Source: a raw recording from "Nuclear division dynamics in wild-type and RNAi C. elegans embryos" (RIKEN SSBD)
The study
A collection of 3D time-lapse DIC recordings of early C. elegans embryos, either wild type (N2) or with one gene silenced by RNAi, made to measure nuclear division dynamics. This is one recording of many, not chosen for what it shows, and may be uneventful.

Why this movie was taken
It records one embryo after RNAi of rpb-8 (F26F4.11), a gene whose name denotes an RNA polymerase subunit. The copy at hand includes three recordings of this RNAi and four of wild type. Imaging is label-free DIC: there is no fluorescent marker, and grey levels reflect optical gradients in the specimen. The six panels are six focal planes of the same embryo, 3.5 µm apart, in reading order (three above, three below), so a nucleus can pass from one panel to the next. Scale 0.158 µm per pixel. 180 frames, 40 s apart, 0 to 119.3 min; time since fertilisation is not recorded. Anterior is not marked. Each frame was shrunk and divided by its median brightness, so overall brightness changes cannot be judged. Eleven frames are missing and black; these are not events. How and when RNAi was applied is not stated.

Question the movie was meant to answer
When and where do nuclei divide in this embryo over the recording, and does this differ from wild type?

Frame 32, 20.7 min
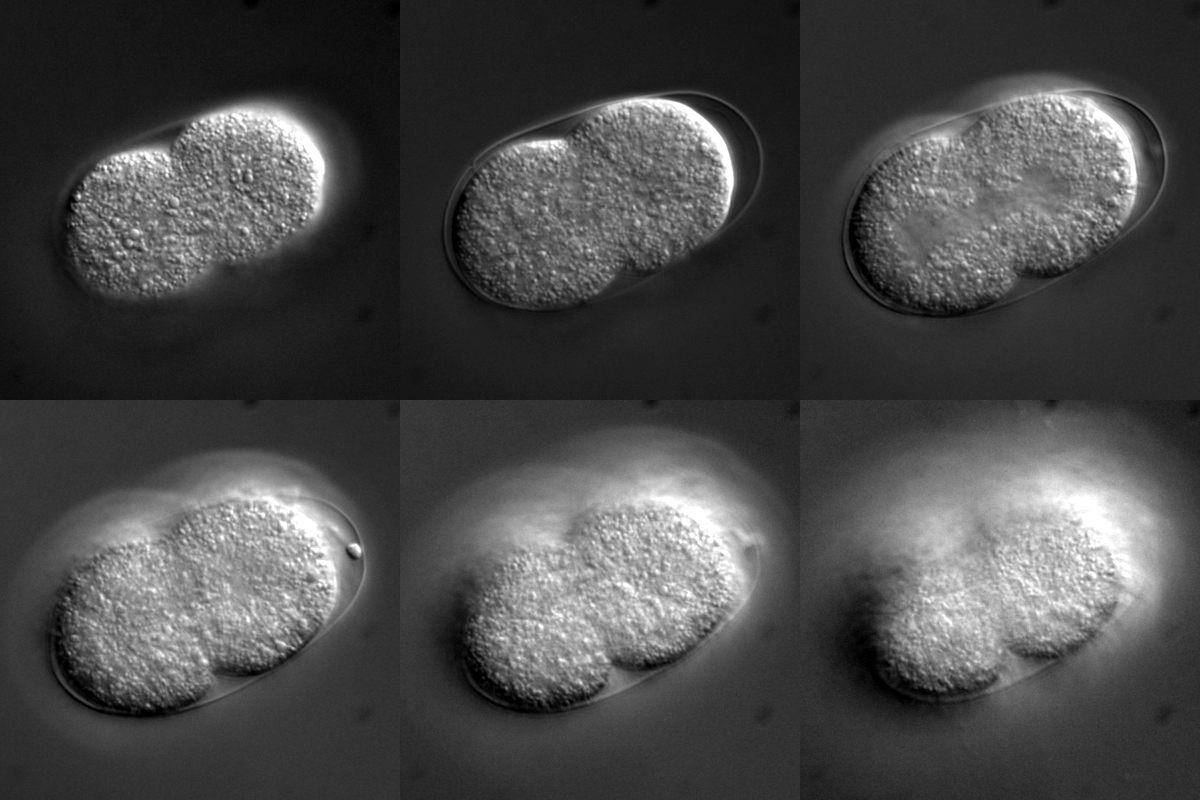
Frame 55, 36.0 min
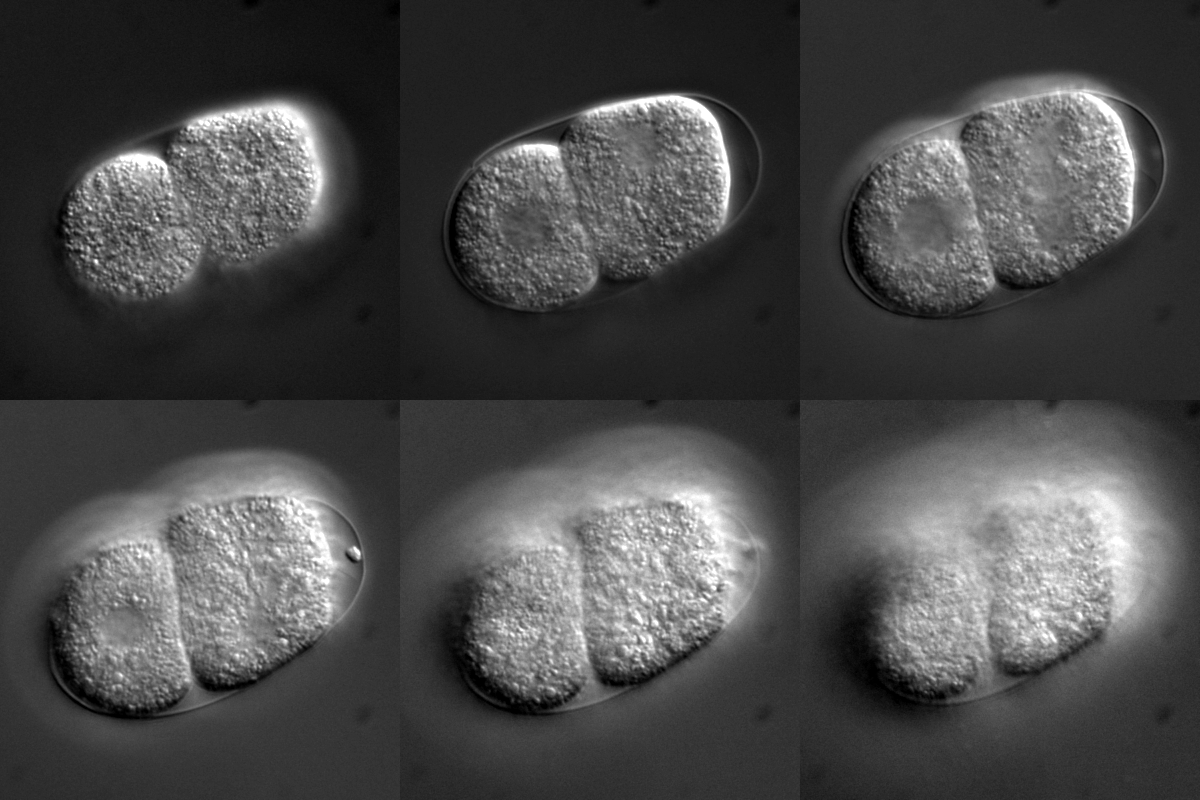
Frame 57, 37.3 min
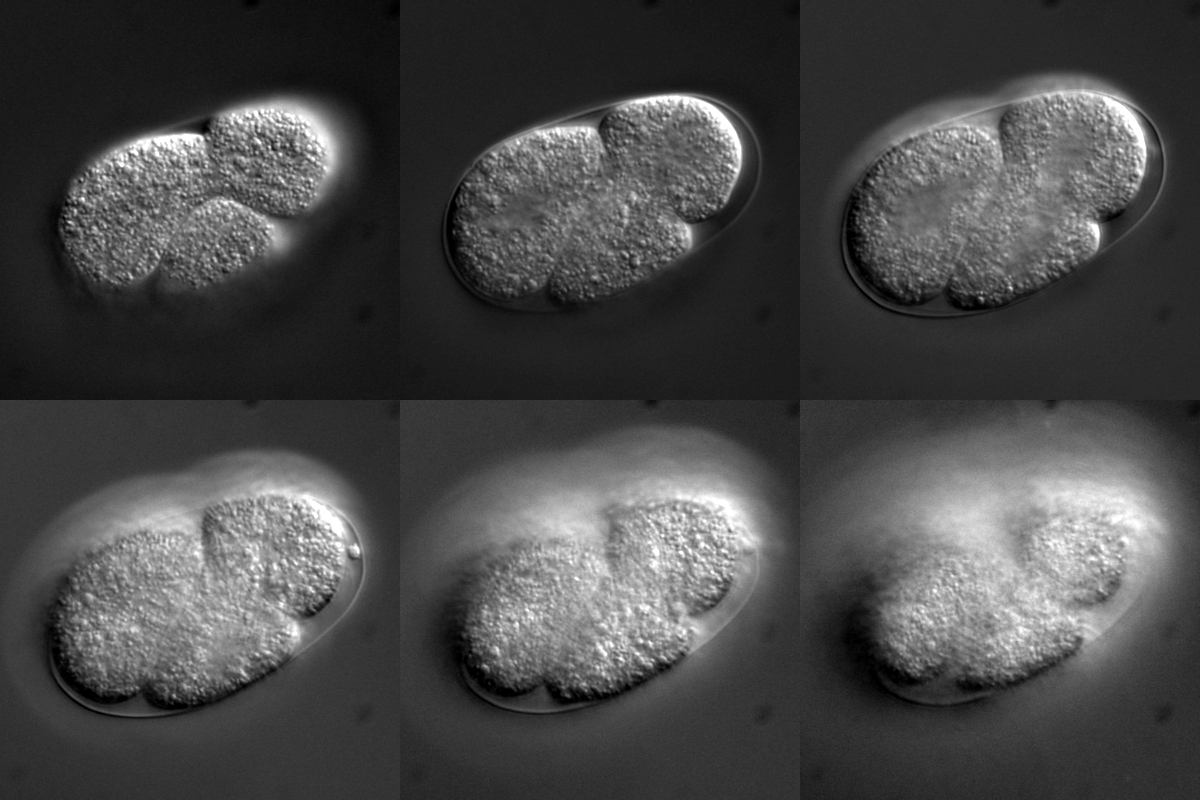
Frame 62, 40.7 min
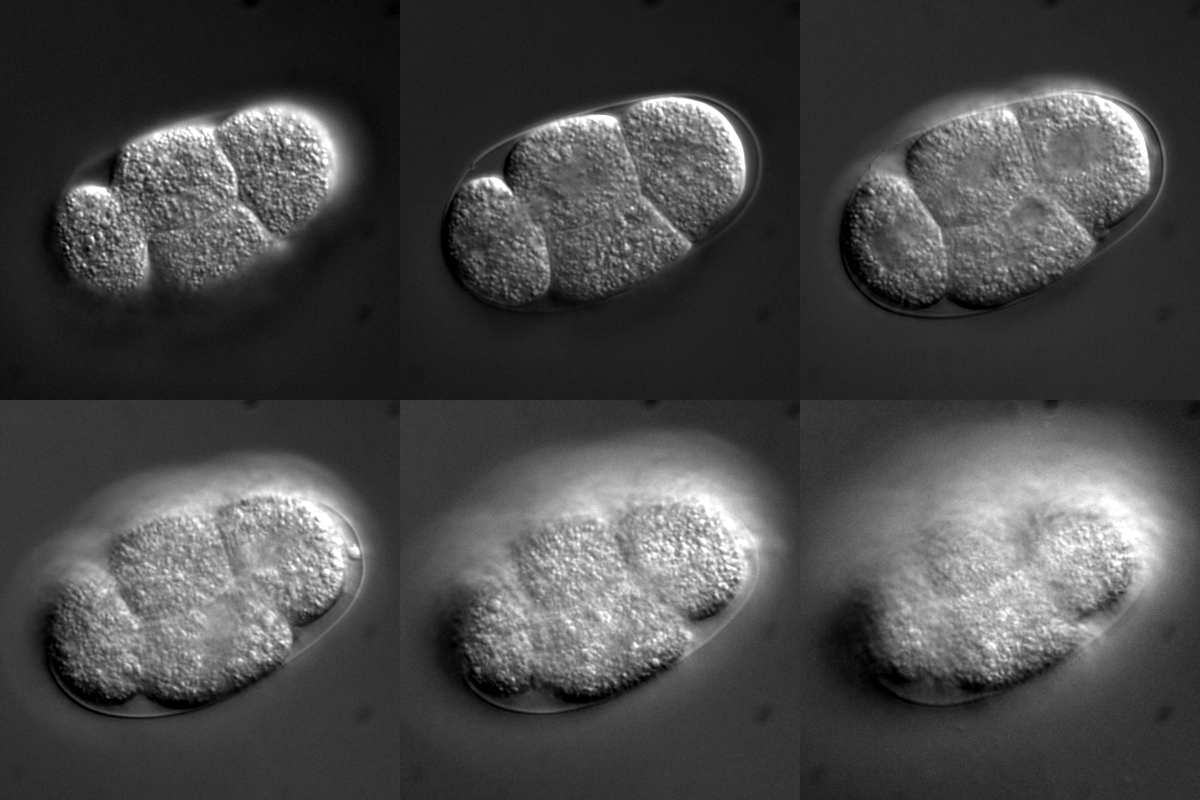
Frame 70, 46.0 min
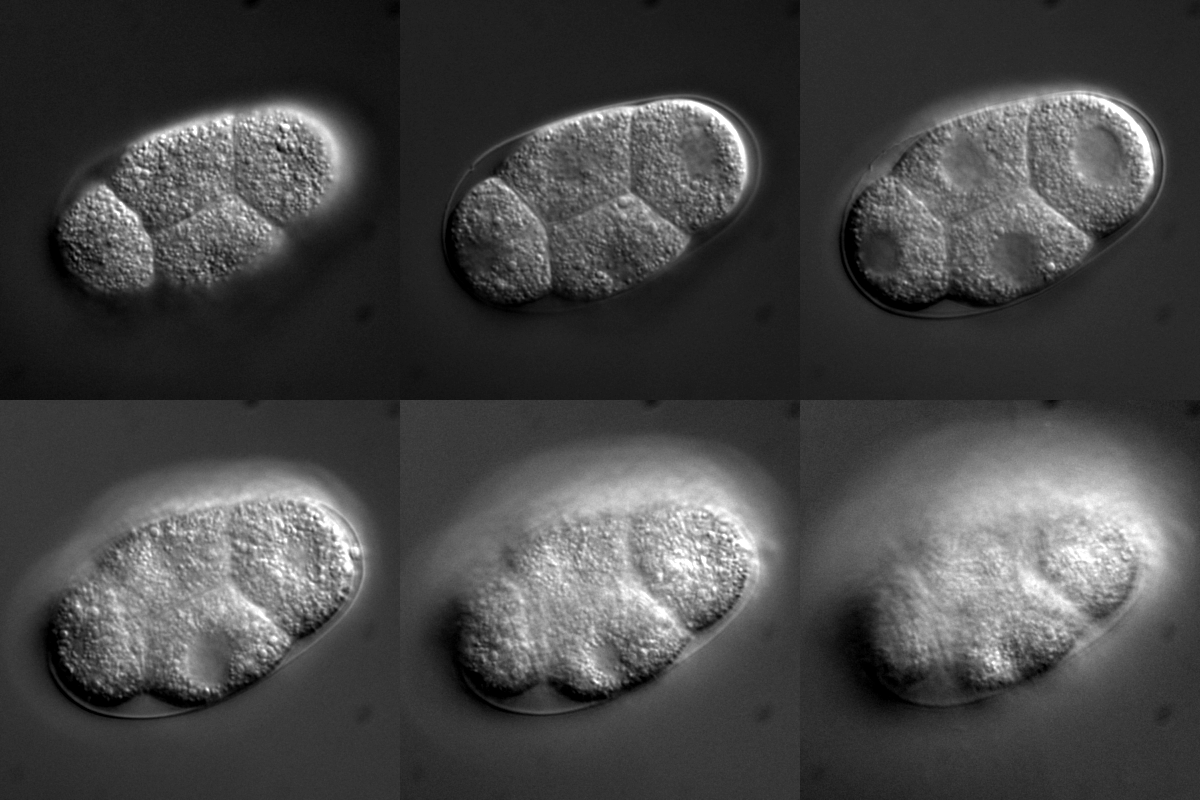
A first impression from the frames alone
Divisions keep their order but run uniformly slower than wild type. Seen in the measurements in the notes: AB rounds are about 16, 18, 20 and more than 28 min apart, against 13–14, 15, 17 and 23–25 min in three wild-type embryos, with two other rpb-8 embryos in between. Known: the earliest cycles run mainly on maternal products. Inference: proportional slowing from the first rounds suggests temperature, or oocytes made with less RNA polymerase, rather than failed zygotic transcription. Temperature is unrecorded.

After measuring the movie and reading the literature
One worm embryo divides a fifth slower throughout
In one of three worm embryos treated to silence an RNA polymerase gene, all four complete rounds of cell division that could be timed ran slower than in every other embryo examined, by about a fifth against the untreated average, but the recordings cannot show whether the gene, temperature or ordinary variation was the cause.

Three tests needed to name a cause cannot be run on these files: logged temperature, same-day wild type, and proof that rpb-8 was depleted. A fourth, the timing of the E daughters as a readout of zygotic transcription, was tried and failed. So what follows is about pace, not cause.

A C. elegans embryo's first cycles run on products loaded into the egg, and the near-synchronous AB waves act as clock ticks. In the main embryo each of the 4 complete intervals from first cleavage to the AB8 wave is longer than in all 5 other embryos opened: 16.0, 16.7, 17.3 and 19.3 min, against wild-type means of about 13.2, 14.1, 14.4 and 16.3. One factor of 1.19 fits these landmarks. Whole-trace stretching gives 1.14-1.25, automatic motion peaks 1.21, and masked re-scoring of the first two rounds 1.17. Division order is kept.

Several results narrow this. 'Uniform' holds only to about 12%, since late/early factor ratio has a 95% range of 0.89-1.12, and raw motion peaks scatter from 1.11 to 1.32 by round. Against the slowest wild-type value the excess falls to 9% in two rounds. Above all, it does not generalise: the two other rpb-8 embryos run at 1.07 and 1.09 times the wild-type mean, overlap wild type in single rounds, and in masked scoring are faster than wild type 030228 over the first two rounds. Wild types span about 8%. RNAi and control were filmed in different years. I therefore claim slowing for one embryo, not for rpb-8 RNAi.

Because the first measured cycle is already slow and the excess does not detectably grow, failure of zygotic transcription is not sufficient as the sole cause; this part of the reader's inference is supported. Its alternatives, temperature or maternal depletion, are not separated. At the published Q10 near 2.8, 1.7 °C would be enough. The same-date sibling is 11% faster, requiring about 1 °C of change that day or an intrinsic difference. Intrinsic whole-clock differences are reported among wild-type embryos, some imaged simultaneously, and proportional slowing by temperature or mutation is described. A wrong frame interval would also mimic it; cropping, tiling, brightness scaling and missing frames would not.

No source paper could be read and the record has no timing result. The finding is a real measurement of a known kind of variation. Same-day wild type at logged temperature, with rpb-8 RNA measured, would settle it.

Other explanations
1. Graded maternal depletion of RNA polymerase by rpb-8 RNAi: about 0.15. Cause untested. For: over P0-AB8 all 3 RNAi exceed all 3 WT (exact one-sided p = 0.05, the smallest possible), and slowing precedes zygotic need. Against: that ranking fails in masked P0-ABx scoring, where WT 030228 exceeds 2 of 3 RNAi; date and genotype are fully confounded (WT Feb-Mar 2003; RNAi 2004 and 2007); knockdown not shown.
2. Failed zygotic transcription as the sole cause: below 0.05. The first interval is already 1.21x. Its decisive test, E-daughter timing, failed, so it could coexist.
3. Frame-interval error (about 48 s instead of 40 s): about 0.05. It would give this exact pattern; the stated 40 s is the only time base.
4. Egg size: unlikely. Main outline 352-363 px long against 339-358 px in WT.
5. Scoring noise: rejected for the main embryo (scale 1.189 ± 0.014 at 1-frame error; automatic and masked scores agree at 1.17-1.21). Not rejected for the siblings' small excess.

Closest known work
Nearest: PMC10763962 (opened). Wild-type embryos fall into slower and faster groups that differ by one global rate with highly correlated cycle times, judged unlikely to be temperature and perhaps maternal; replicates of one RNAi also vary widely. Same: global scaling and replicate spread. Differs: fluorescent lineages of other embryos; rpb-8 not seen in the passages read. Left as new: only that one rpb-8 RNAi embryo in this collection is such a slow case.
PMC4501849 (passages): slowing by temperature or mutation is global with relative timing kept (citing Schnabel 1997, Nair 2013).
PMC12394406 (passages): early cycles, C. elegans included, have Q10 about 2.8.
PMC4152275 (passages): Ea/Ep cycle shortens selectively (42 to 32 min) in wee-1.1 mutants, a lineage-specific rather than global change.
PMC2265476 (opened): no match for the terms searched, including rpb-8.
PMC3276164 (ama-1 alleles): search result only, not opened.

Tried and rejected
A nuclear-visibility index was too noisy to time rounds. E-daughter division was looked for in two middle planes: two large internal nuclei appear in WT 030206 at about frames 130-140 with no clear counterpart in the main movie by 180; this is a failed measurement, not a negative result. Pronuclear meeting to P0 furrow is about 14 frames in main and 13 in 071016_03, within scoring error, and WT start too late to compare. Day-wide temperature alone is weakened by the faster same-date sibling; within-day change is not excluded. Group-level slowing by rpb-8 RNAi was considered and not kept.
Data handling: the same frames and planes were used in all movies; per-frame brightness scaling does not move furrow times; black frames were left out. One landmark in the main movie (AB) falls on a black frame and ABx lies beside one (82), each costing at most about one frame, against an accumulated excess of about 18 frames by AB8. Shrinking, tiling and normalisation cannot stretch time; a wrong frame interval could.

